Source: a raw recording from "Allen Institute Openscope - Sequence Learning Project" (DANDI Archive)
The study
Head-fixed mice on a running wheel passively watch three 2 s greyscale natural movie clips (A, B, C) during two-photon imaging of four visual cortical areas at two depths each. Random-order sessions with grey screen come before and after training sessions, in which A-B-C repeats for 50 min, followed by 20 min of random order.

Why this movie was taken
One of many recordings, not chosen for what it shows; it may be uneventful. Training session, repeats 159-169 of 500, 16 min in, no earlier training on record. Awake female mouse 688425, 145 days, Cux2-CreERT2;Camk2a-tTA;Ai93(TITL-GCaMP6f); primary visual cortex, 280 µm deep. GCaMP6f in upper-layer excitatory neurons brightens when a cell fires. Left: fluorescence, fixed contrast. Right: same field, dF/F against each pixel's median in this clip, black 0% to white +55%; steady brightness is therefore removed. Flickering speckle is noise. Clip 0-59.32 s, 142 frames, about 0.42 s apart, each averaging 4 raw frames; single plane, motion-corrected, smoothed; 1.21 µm per pixel. Clips run back to back: A at 0.8 s, B at 2.8 s, C at 4.8 s, then every 6 s each; C is already on at 0 s. Running speed 0 cm/s throughout.

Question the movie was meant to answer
Do cortical neurons come to predict a learned sequence, and which cells, if any, change brightness with particular clips or repeats?

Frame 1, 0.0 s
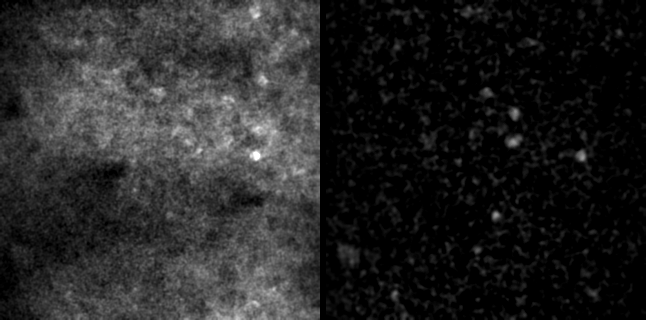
These are Cux2-lineage excitatory neurons of mouse primary visual cortex, 280 µm down, probably in deep layer 2/3 or near the layer 4 border. They receive visual drive relayed from thalamus through layer 4, along with recurrent input from neighbours and feedback from higher areas, while local inhibition normally keeps firing sparse. Spikes open calcium channels, and calcium binding brightens GCaMP6f, which in other work rises within tens to hundreds of milliseconds and decays over several hundred, so each signal trails the spiking. The diffuse glow between somata is probably neuropil, the mesh of labelled dendrites and axons, and the dark patches are probably blood vessels or their shadows.

After some 160 repeats of A-B-C, each clip reliably foretells the next. The experiment asks whether cells merely respond to clip content or come to signal what is expected; a fixed order alone cannot easily separate the two.

Now, about 1.2 s into clip C in a stationary mouse, the population is sparsely active: a handful of soma-sized spots, including two close neighbours near the centre and one bright cell to their side, stand above their own medians, while most of the tissue stays near baseline. They may be responding to C, carrying calcium over from B, or firing spontaneously; only recurrence across repeats can tell.

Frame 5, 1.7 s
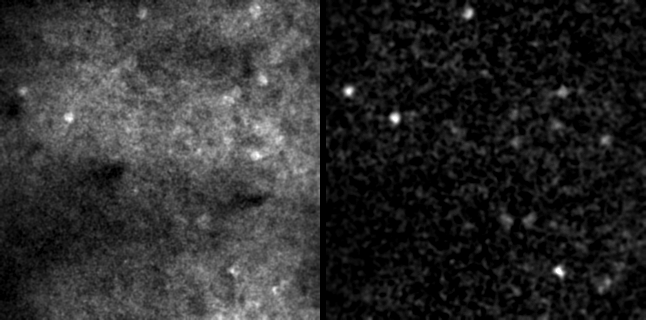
The active set turns over as clip C gives way to A at 0.8 s, while firing stays sparse. The upper member of the central pair brightens further at 0.4 s, then drops to near baseline within about 0.4 s, consistent with spiking stopping and calcium being cleared; the lower member stays faintly active, off and on, into A. Other neurons take brief turns: one left of centre peaks late in C, one at the right edge around the switch, and another left of centre about half a second into A.

Now, 0.9 s into A, four well-separated cells stand out. Three of them, at the far left, the top and the lower right, were already raised near the switch, dipped, then rose again, suggesting two bouts of spiking rather than one slow decay. The fourth, on the left, is newly bright. Changing image content probably drives successive cells within their receptive fields, with inhibition limiting how many join.

Activity around the switch is too early to credit safely to A. It could reflect late C, spontaneous firing or anticipation, and one pass cannot separate them.

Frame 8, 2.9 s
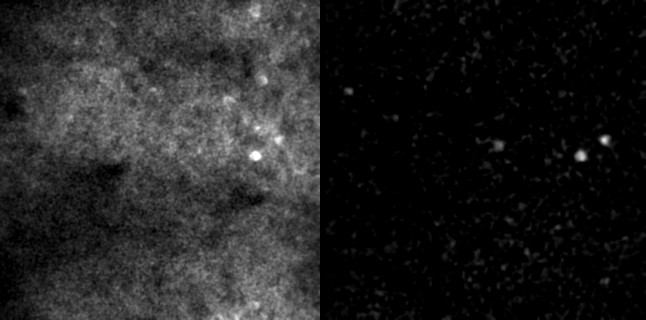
Clip A engages different neurons in turn, and its last second passes through yet another small set. The top and lower-right cells fall to near baseline within about 0.4 s, while the far-left cell peaks near 2.1 s and then declines, so its spiking probably lasted longer. The upper member of the opening central pair has one brief turn at 2.1 s, so this neuron has now fired in both C and A. By 2.5 s another near the centre has risen, and a right-side neuron, only faintly raised before, jumps past the display limit, probably from a short burst of spikes. This one-after-another recruitment would fit cells tuned to different moments of A.

Now, just after the switch to B, that right-side neuron is dimming as its neighbour, already bright at rest, rises. Given visual latency and averaging, this rise may belong to late A, B onset, anticipation or chance. The background also drops across the field, perhaps from quieter neuropil, though slight focus or light changes could contribute.

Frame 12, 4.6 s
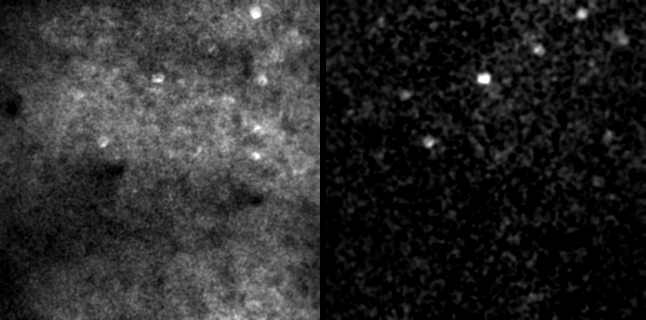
Clip B's first second recruits almost no one here, then its later part drives a sudden burst of firing. The right-hand pair fades to near baseline by 3.8 s as calcium is cleared, leaving the far-left cell weakly active and one left-side neuron just starting to rise. By 4.2 s that neuron and at least four scattered others brighten together, so a shared input, probably a change in B's images, is likelier than independent chance firing.

The group then turns over within 0.4 s. Two left-side cells drop sharply, suggesting brief spiking, while the top cell stays bright and probably fired longer. Three others take over, one passing the display limit. The faint background also rises, most in the upper field, which may be neuropil input growing, though focus or light drift could contribute.

The 4.6 s activity precedes C, so it could be late-B drive or anticipation; later repeats must show whether the same cells return.

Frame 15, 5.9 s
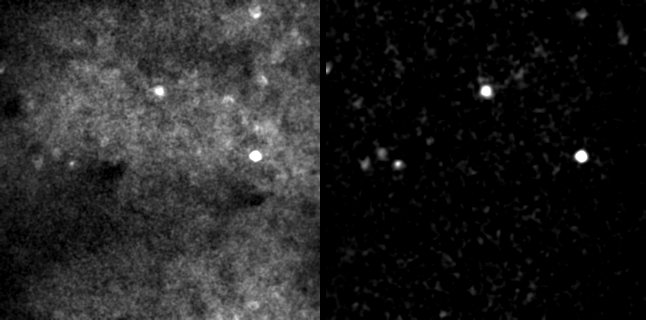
Clip C takes over from B, and the active set passes to new neurons, most clearly between two close neighbours above the centre. The upper one, already firing in late B, stays past the display limit at 5.0 s, then fades over about a second. The lower one rises faintly at 5.0 s and exceeds the limit by 5.9 s, so nearby cells apparently fire at different moments despite sharing local input. A left-of-centre cell peaks at 5.0 s, and a right-side cell, bright at rest, jumps at 5.5 s and stays high, suggesting sustained spiking or a strong burst. Late-B cells decay, a left-edge cell has a brief turn, and three clustered left-side cells have just risen.

At 0.0 s, the same point in C, a different central pair was active, but this right-hand cell was raised and the lower neighbour faintly so, a first hint of recurrence. The left-of-centre cell also flared in that C, but over a second later in the clip. Two passes cannot exclude chance or separate drive from expectation. The background falls again, perhaps as neuropil input ebbs or focus drifts.

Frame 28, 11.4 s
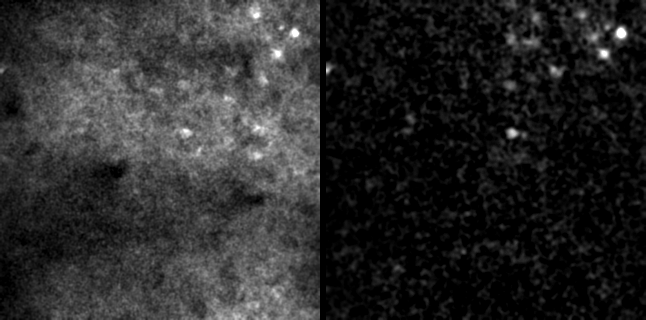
V1 leaves C's ensemble quietly, responds weakly to the second A, then fires strongly again in late B. The two dominant C neurons dim by 6.7 s, before A begins, and are near baseline about a second later, as expected when spiking stops and calcium is cleared. At 7.6 s, nearly the same point in A that held four bright cells at 1.7 s, only faint signals appear, and the far-left cell of that pass stays weak. Arousal, adaptation or chance spiking could each weaken a response to the same images.

Some firing does look repeatable. At 8.0 s the upper cell of the opening central pair fires, just over a second into A as on the first pass, alongside a left-edge cell. The near-centre cell that rose late in the first A returns weakly by 8.4 s. In late B the top cell returns and the upper central one weakly, while two left-side neurons fire in turn at sites not used before.

An upper-right neuron, also active around the last B-to-C switch, outlasts this one, joined by a neighbour and a central cell. The central neighbours and right-hand cell, strong in the last C, are not clearly raised 0.6 s in.

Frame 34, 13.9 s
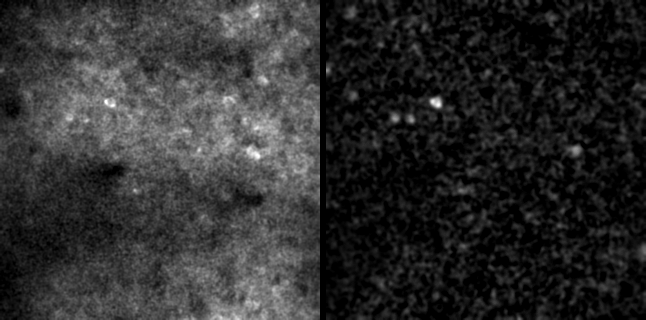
V1 passes C's activity through successive small ensembles, then enters the third A with little firing. The central neuron peaks past the display limit at 11.8 s and is near baseline by 12.6 s, while the upper-right pair also fades. Two neighbouring lower-right neurons fire in turn, one at 11.8 s and the other at 12.2 s, each dropping within about 0.4 s, which suggests brief bursts. The right-hand cell, strong in the previous C, is not clearly raised, which weakens the earlier hint that C reliably recruits it.

At 12.6 s two right-side neurons jump together, with a cluster on the left. The lower right-side cell drops within 0.4 s, but the one at the edge stays bright into A. It rises too early to be safely credited to A, so late-C drive, anticipation or spontaneous firing could explain it; the edge cell of the first C-to-A switch lay elsewhere.

By 13.9 s A has recruited three left-side cells and, modestly, a neighbour of the resting-bright right-hand cell. One of the three also fired about 0.9 s into the first A and only weakly in the second, so A's response recurs in part and varies in strength.

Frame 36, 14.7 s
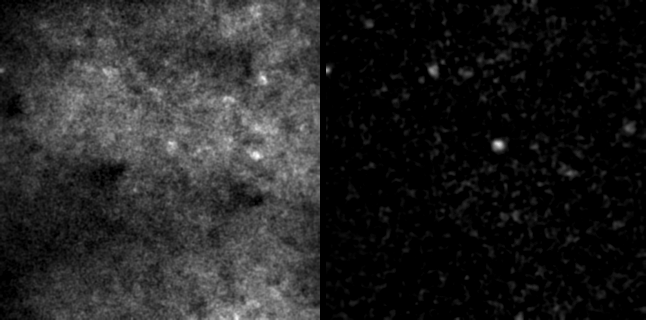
Clip A's last second hands activity from its mid-clip cells to a new, sparse set, and one participant now looks repeatable. The brightest left-side cell collapses within 0.4 s, and its two companions and the right-hand cell also fade, suggesting brief spiking followed by calcium clearance.

A central neuron rises at 14.3 s and strengthens by 14.7 s, with an upper-left cell just joining it. The same central neuron rose late in the first A and, weakly, late in the second, so it has fired at nearly the same moment on all three passes. That favours drive by A's closing images, with a strength that varies. Because the order is fixed, a signal anticipating B at 14.8 s would look the same, but a response to B is excluded. The left-edge cell also jumps to the display limit at 14.3 s, as it did in the second A, although it has fired in C too and was not active late in the first A, when a different far-left cell was.

The background falls too, as it did around the first A-to-B switch, perhaps from quieter neuropil or from focus drift.

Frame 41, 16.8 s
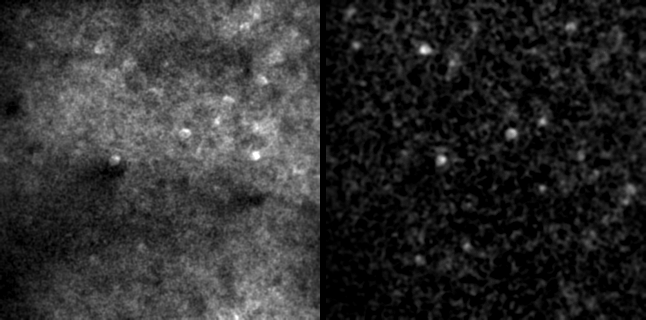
Early B recruits V1 more strongly than on the first pass, then late B draws in a scattered group that differs from before. The late-A central neuron is near baseline within 0.4 s. By 15.1 s, about 0.3 s into B, the right-hand cell that is bright at rest exceeds the display limit, stays near it until 16.0 s, then fades by 16.8 s, suggesting a strong burst or prolonged spiking followed by calcium clearance. The same cell rose around the first A-to-B switch, a hint of recurrence, but it has also fired strongly in C, so it is not selective for B's start.

Other cells take shorter turns: a left-central one peaks at 15.1 s, an upper-right one at 15.6 s and a right-edge one at 16.0 s. By 16.8 s an upper-left, a left-central and a central neuron are active, the last being the one that peaked 1 s into the previous C. The top and upper central cells of the first two late-B periods stay silent, so their recurrence fails here. The faint background again rises through late B, perhaps as neuropil input grows.

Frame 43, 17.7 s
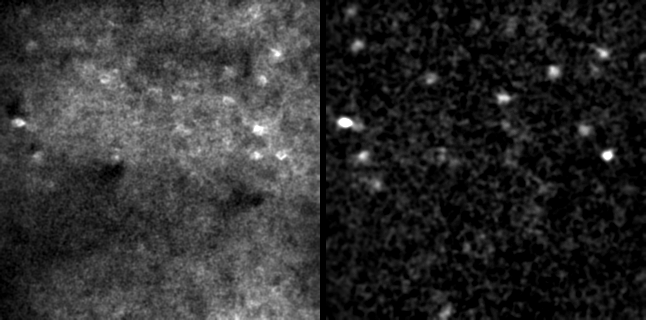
Clip C replaces late B's ensemble in two steps, ending in a burst shared by scattered neurons. By 17.2 s, about 0.4 s into C, the late-B upper-left and central cells are at or near baseline, so their spiking had probably stopped around the switch. The left-central cell strengthens, suggesting continued firing, then drops by 17.7 s. Another upper-left cell takes a turn, and an upper-right neuron rises.

By 17.7 s that upper-right neuron has brightened further, while a far-left and a right-side cell jump past the display limit and a central, another upper-right and two left-side cells join. Such synchrony suggests shared drive, and its timing allows a visual response to C's images rather than only carry-over from B. The second upper-right neuron also fired strongly about half a second to a second into the last C, a recurrence that favours drive by C's images. The central neighbours of the first full C are not clearly raised, and the far-left cell is a newcomer, distinct from those that fired in late A, so C's ensemble still varies. The background is close to its highest so far, as expected if much of the surrounding neuropil is active.

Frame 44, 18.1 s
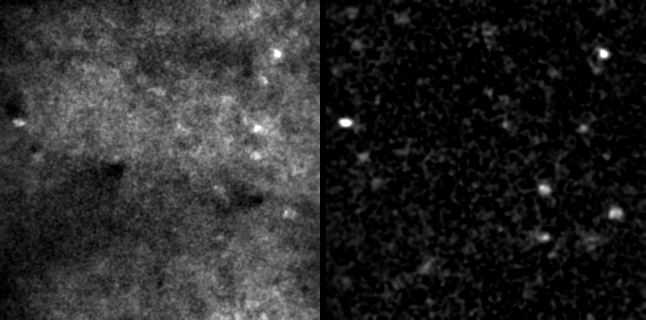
The synchronous burst breaks up within 0.4 s, and mid-C activity passes to a new, smaller set of neurons. The right-side cell falls from beyond the display limit almost to baseline, while the central cell, the first upper-right cell and the left-side cells also fade, so their shared drive was probably brief, perhaps cut short by local inhibition. The drop is fast but fits GCaMP6f once spiking stops, since half-decay after visual responses averaged 0.14 s in one mouse line (PMC4177405).

The second upper-right neuron instead climbs past the display limit, suggesting continued spiking or a second burst. The far-left cell remains at the limit but dims in raw fluorescence, as expected if its calcium is starting to clear.

Three lower-right neurons now rise together, 1.3 s into C, one of them faintly active since the start of the clip, which would fit a new feature in the images. The lower-right cells that flared at a similar point in the previous C lie at other sites, so this is not a recurrence. The neighbours above the centre that led the first full C remain quiet.

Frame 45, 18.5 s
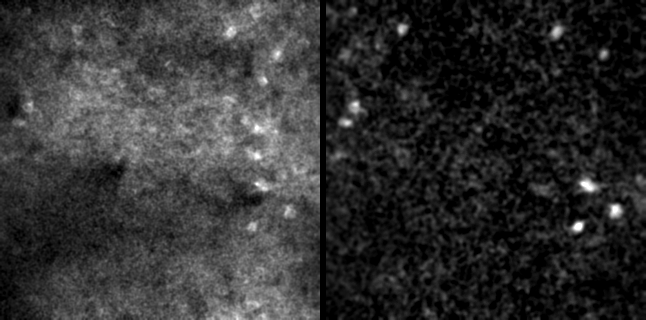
V1 recruits another ensemble late in C, 1.7 s in, through a fast exchange of neurons within the same lower-right patch, roughly 100 µm across. Two of the three cells that had just risen there fall to or near baseline within 0.4 s, suggesting brief spiking. The third, nearest the edge, brightens close to the display limit and so probably kept firing. Two different neurons, each about 45 µm from it, jump from near baseline to that limit. The steady position of the edge cell argues against a sideways shift of the tissue, so nearby cells are probably tuned to successive image features.

Elsewhere, the far-left and upper-right cells dim as calcium clears, while another far-left cell, one near the top edge and an upper-left cell rise.

A late burst also came at 12.6 s, the matching point in the previous C, but in other neurons. Late C may therefore recruit V1 again without recruiting the same cells. Anticipation of A, due in 0.3 s, remains possible, but a response to A does not.

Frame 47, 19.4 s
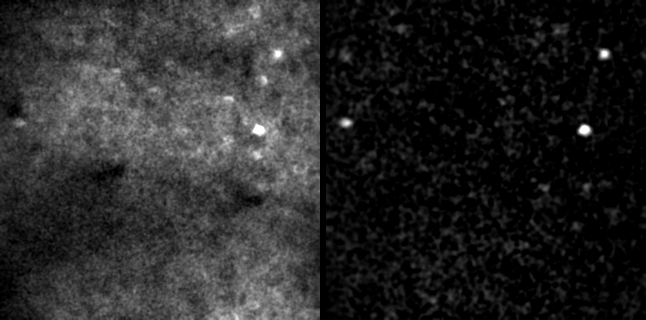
V1 lets go of C's late ensemble as A begins at 18.8 s, and its activity narrows to three well-separated neurons. In the lower-right patch the edge cell fades first, while its two partners stay bright until 18.9 s and are near baseline by 19.4 s. The upper-left cell and the one near the top edge follow the same course, so their spiking probably ended around the switch. So near-simultaneous a fall, along with a dimmer background, could reflect withdrawn shared input, perhaps helped by inhibition.

A right-hand cell, also bright at rest and just above the one that fired early in B, instead reaches the display limit by 18.9 s and stays there, suggesting continued firing into A. Its rise starts too near the switch to credit safely to A, and it had been modestly raised in mid-C. The upper-right cell that recurs in C also re-strengthens, and the far-left cell from mid-C stays active. Apart from these carried-over cells, A's opening recruits almost no one. Early A recruited few cells in the previous two passes too, so weak drive by its opening images is plausible.

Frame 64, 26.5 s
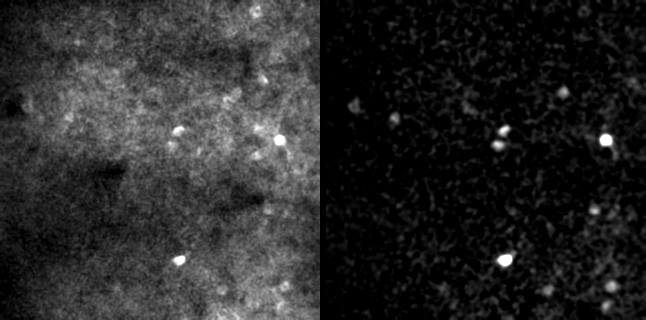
V1 stays sparse through the rest of A, B and C, then recruits a larger ensemble late in the next A. At 20.6 s, late in A, only an upper-left and a lower-right neuron stand out; the far-left and left-edge cells are quiet, and the central late-A neuron is barely raised. A left-central cell takes a brief turn 0.7 s into B. At 22.7 s, late in B, a far-left cell last seen late in C fires with a left-side neighbour, as faint background again rises, perhaps reflecting neuropil input.

At 24.0 s, 1.2 s into C, the right-hand cell that bridged the last C-to-A switch is again past the display limit. It began in B and outlasts C, so it is not clip-selective. A central neuron, new to this movie, exceeds the limit by 25.2 s, just into A.

At 26.5 s the late-A neuron just below it fires strongly, now late in every A so far, which favours drive by A's closing images over chance, though anticipation of B would look alike. A right-side cell and a lower central neuron are also past the limit. The right-side cell jumped 1.7 s into the first A too, but here it also fired at A's onset, so it is a weaker case.

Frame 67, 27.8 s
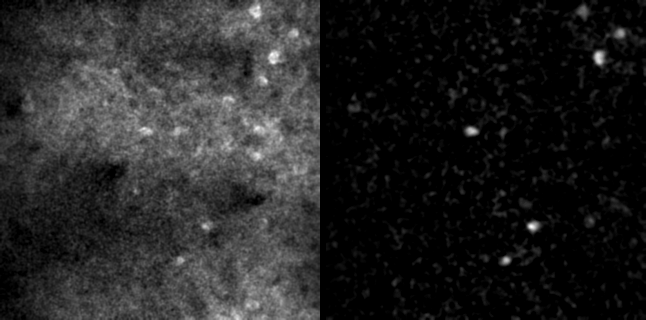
V1 lets late A's ensemble decay through the switch to B at 26.8 s, then recruits a few well-separated neurons over B's first second. The central pair fades from the lower, late-A member first, and the right-side cell dims step by step to near baseline by 27.8 s, as expected when spiking stops and calcium is cleared. The lower central neuron stays past the display limit until 27.3 s before dropping, so it probably fired longer or more strongly. The cell near the top edge that fired in late C has a brief turn at 26.9 s, too near the switch to credit to B.

By 27.3 s another lower central neuron has jumped and a left-central cell is rising. By 27.8 s an upper-right pair joins, late enough to fit B's images. The left-central cell also fired 0.7 s into the previous B, and the inner upper-right cell rose faintly at this point in the second B, so drive by B's images gains support. The outer upper-right cell has instead favoured late B and early C. Neither the right-hand cell nor its companions from the third B return, so early B's response still varies between repeats.

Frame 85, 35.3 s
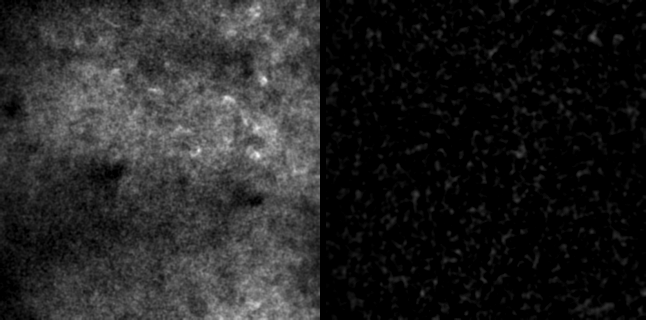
V1 carries small, changing ensembles through late B, C and the next A, then falls nearly silent during B and into C. The inner upper-right cell is near baseline by 28.6 s, while its outer partner passes the display limit, holds through the switch and then fades. This outer cell also bridged the first two B-to-C switches; because its rise began in B, C's images cannot have started it. A left-edge neuron dominates at 30.3 s, 1.5 s into C, and two lower central neurons fire together at 30.7 s. Two upper-left neurons follow 0.8 s into A. At 32.4 s the late-A central neuron rises modestly, its sixth late-A response in six passes. By 32.8 s scattered central, right-edge and other cells are active, which the A-to-B switch comes too late to explain.

From 33.7 s to 35.3 s, 0.5 s into C, almost no cell stands out. Lower arousal, stronger inhibition or chance could explain this lull. Resting-bright cells stay sharp and in place, so a focus shift is unlikely. Single spikes often go undetected in this mouse line (PMC8060029), so the lull means few bursts, not certain silence. Familiar clips evidently do not guarantee firing here.

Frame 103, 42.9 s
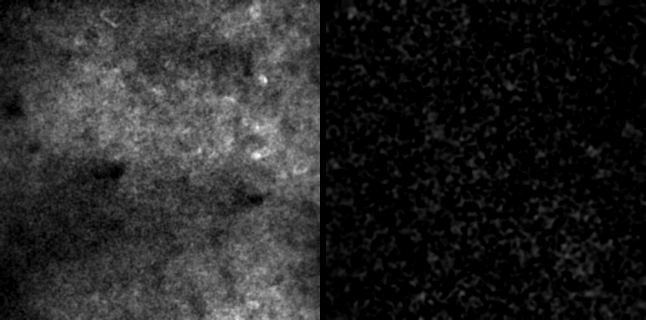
V1 recovers from the lull within 1.3 s, so it was not a lasting shutdown, then passes activity through small sets before quieting again. Late C at 36.6 s recruits scattered cells; one on the upper right is brighter still at 37.9 s, 1.1 s into A, suggesting renewed or continued spiking as three other cells join. All four are near baseline 0.3 s into B, and the late-A central neuron misses this pass for the first time.

A thin, branched process at upper left lights up faintly in A's last moment and flares past the display limit 0.3 s into B, probably a dendrite loading calcium from backpropagating spikes or a local dendritic event. It stays bright for more than a second and is gone by 41.2 s. As its start precedes the switch, B's images cannot have begun it. Nearby, an upper central soma is weakly active through B and into C; it is not the earlier top cell, which stays quiet.

The background rises in late B again, but also in late C, so that rise is not B-specific. At 42.9 s, 0.1 s into A, C's few active cells have decayed and no soma stands out, giving no visible anticipation of A on this pass.

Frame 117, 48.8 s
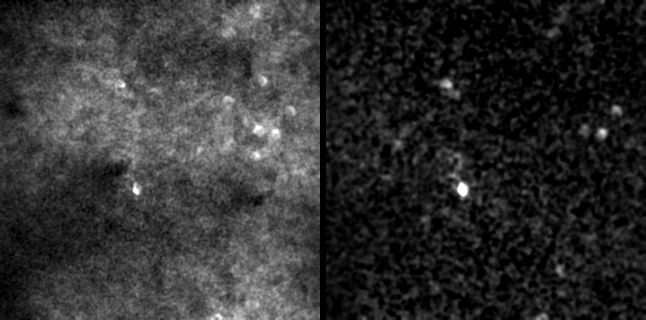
V1 stays quiet through A and early B, then recruits neurons more strongly from late B into early C. One second into A, four or so cells brighten only weakly, and most are near baseline 0.2 s into B. By 45.9 s, 1.1 s into B, the lower of two touching left-central neurons is faintly raised; its upper neighbour dominates by 46.7 s, still in B. Its signal then dips and returns twice by 48.8 s, so it probably fired in repeated bouts across C.

Early C brings back several known cells. At 47.1 s the outer upper-right neuron again fires around a B-to-C switch, with a right-side cell. At 47.5 s the far-left cell that burst about 0.9 s into an earlier C fires 0.7 s in, with a right-hand cell bright at rest, and by 48.0 s the upper-right cell of two earlier C passes is weakly raised. Such returns favour drive by image content, with variable strength.

At 48.8 s, just as A begins, a neuron below the central vessel flares past the display limit, probably from a burst; faint signal above it may be its dendrite or neighbours. Two right-side cells rise too, one of them already active in early C. All reflect late C, spontaneous firing or anticipation, not A's images.

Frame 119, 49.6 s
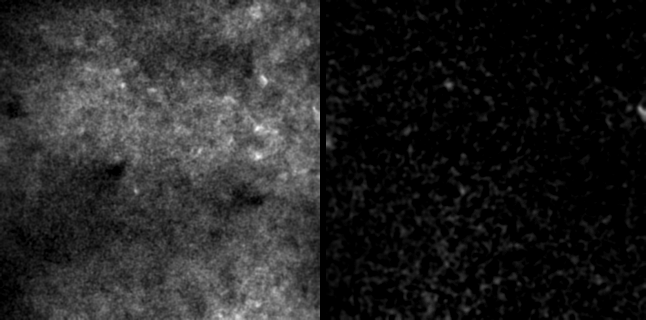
V1 drops the firing group from the C-to-A switch almost at once, and A's first 0.8 s again recruits very few neurons. The two right-side cells are near baseline by 49.2 s. The cell below the vessel dims in two steps and is almost cleared by 49.6 s, suggesting a short burst that ended near the switch. The left-central cell decays more slowly, so it may have fired a little longer.

One left-side neuron takes a brief turn at 49.2 s, 0.4 s into A, late enough to fit A's opening images. It has also fired in late B and late C, however, so it is not selective for A, and a single event could be spontaneous. By 49.6 s it has nearly gone and only a structure cut off by the right edge stands out, at a site not used around earlier C-to-A switches. The whole background falls as well. Resting-bright cells stay in place and lose little sharpness, so tissue movement is an unlikely cause, and less active neuropil probably contributes to the quieting.

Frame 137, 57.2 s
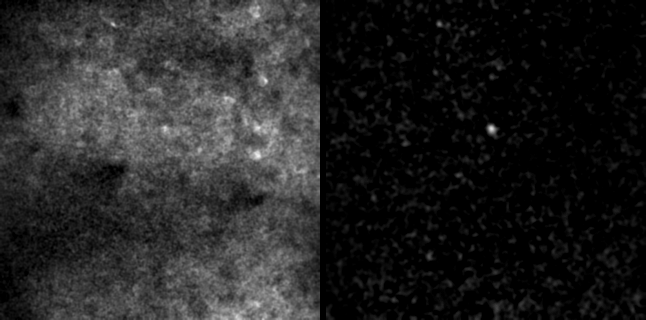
V1 stays nearly silent into B, then fires sparsely from mid-B through C before quieting again in A. No cell stands out 0.1 s into B, but by 51.7 s, 0.9 s in, an upper central neuron and a weaker-lasting left-central neighbour below are both past the display limit. The neighbour clears within a second; the same cell fired early or midway in several earlier B clips and not seen in A or C, so it is the best candidate here for a B-driven cell. The brighter neuron stays past the limit until 0.6 s into C, suggesting sustained or renewed spiking. It lies just below the upper central cell of earlier late-B passes and was strong in the first full C, so it does not support that cell's recurrence.

Several cells join weakly in C, then give way to lower-central and left-side cells around 54.7 s. The background on this pass is lower in late B than through C.

Early A brings one left-side cell, which also fired just after A began on the last pass; only weak signals remain 1.2 s in. A central neuron seen at 57.2 s, 0.4 s into B, was already up at the switch, so B's images did not start it. The thin process at upper left also brightens weakly there, as it did around an earlier A-to-B switch.

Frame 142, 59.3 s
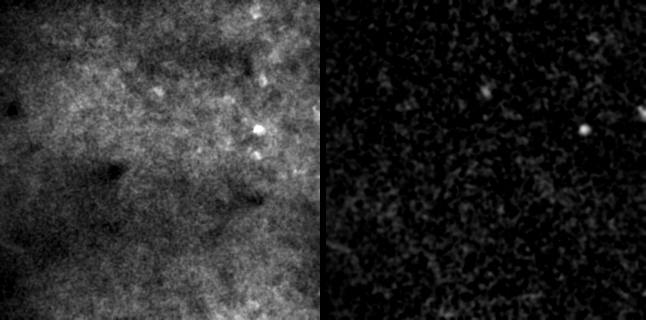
V1 fires only a few neurons at a time through B, then carries one strong responder into C. The central neuron peaks past the display limit 0.8 s into B as the inner upper-right cell flares. Both fade within a second as calcium clears, and another upper-right cell takes a brief turn. The inner upper-right cell also brightened 0.7-1.0 s into B on four earlier passes, mostly weakly, so drive by B's images gains support, though not on every pass.

A right-hand cell, the upper of the two that are bright at rest, jumps at 58.5 s, before C, and is dimming by 59.3 s. C's images cannot have started this; late-B drive, anticipation or spontaneous firing could, and this cell has fired in all three clips. The edge structure seen in the previous A reappears 0.5 s into C, so it is not clip-selective, while the top cell stays quiet.

Across ten passes firing is tied to clip time more than chance predicts but weakly, and single cells drop in and out. The clearest, the late-A central neuron, fired late in each of the first six A clips and in none of the last four. Image drive with varying strength explains this as well as prediction does, so this minute shows no clear prediction signal.

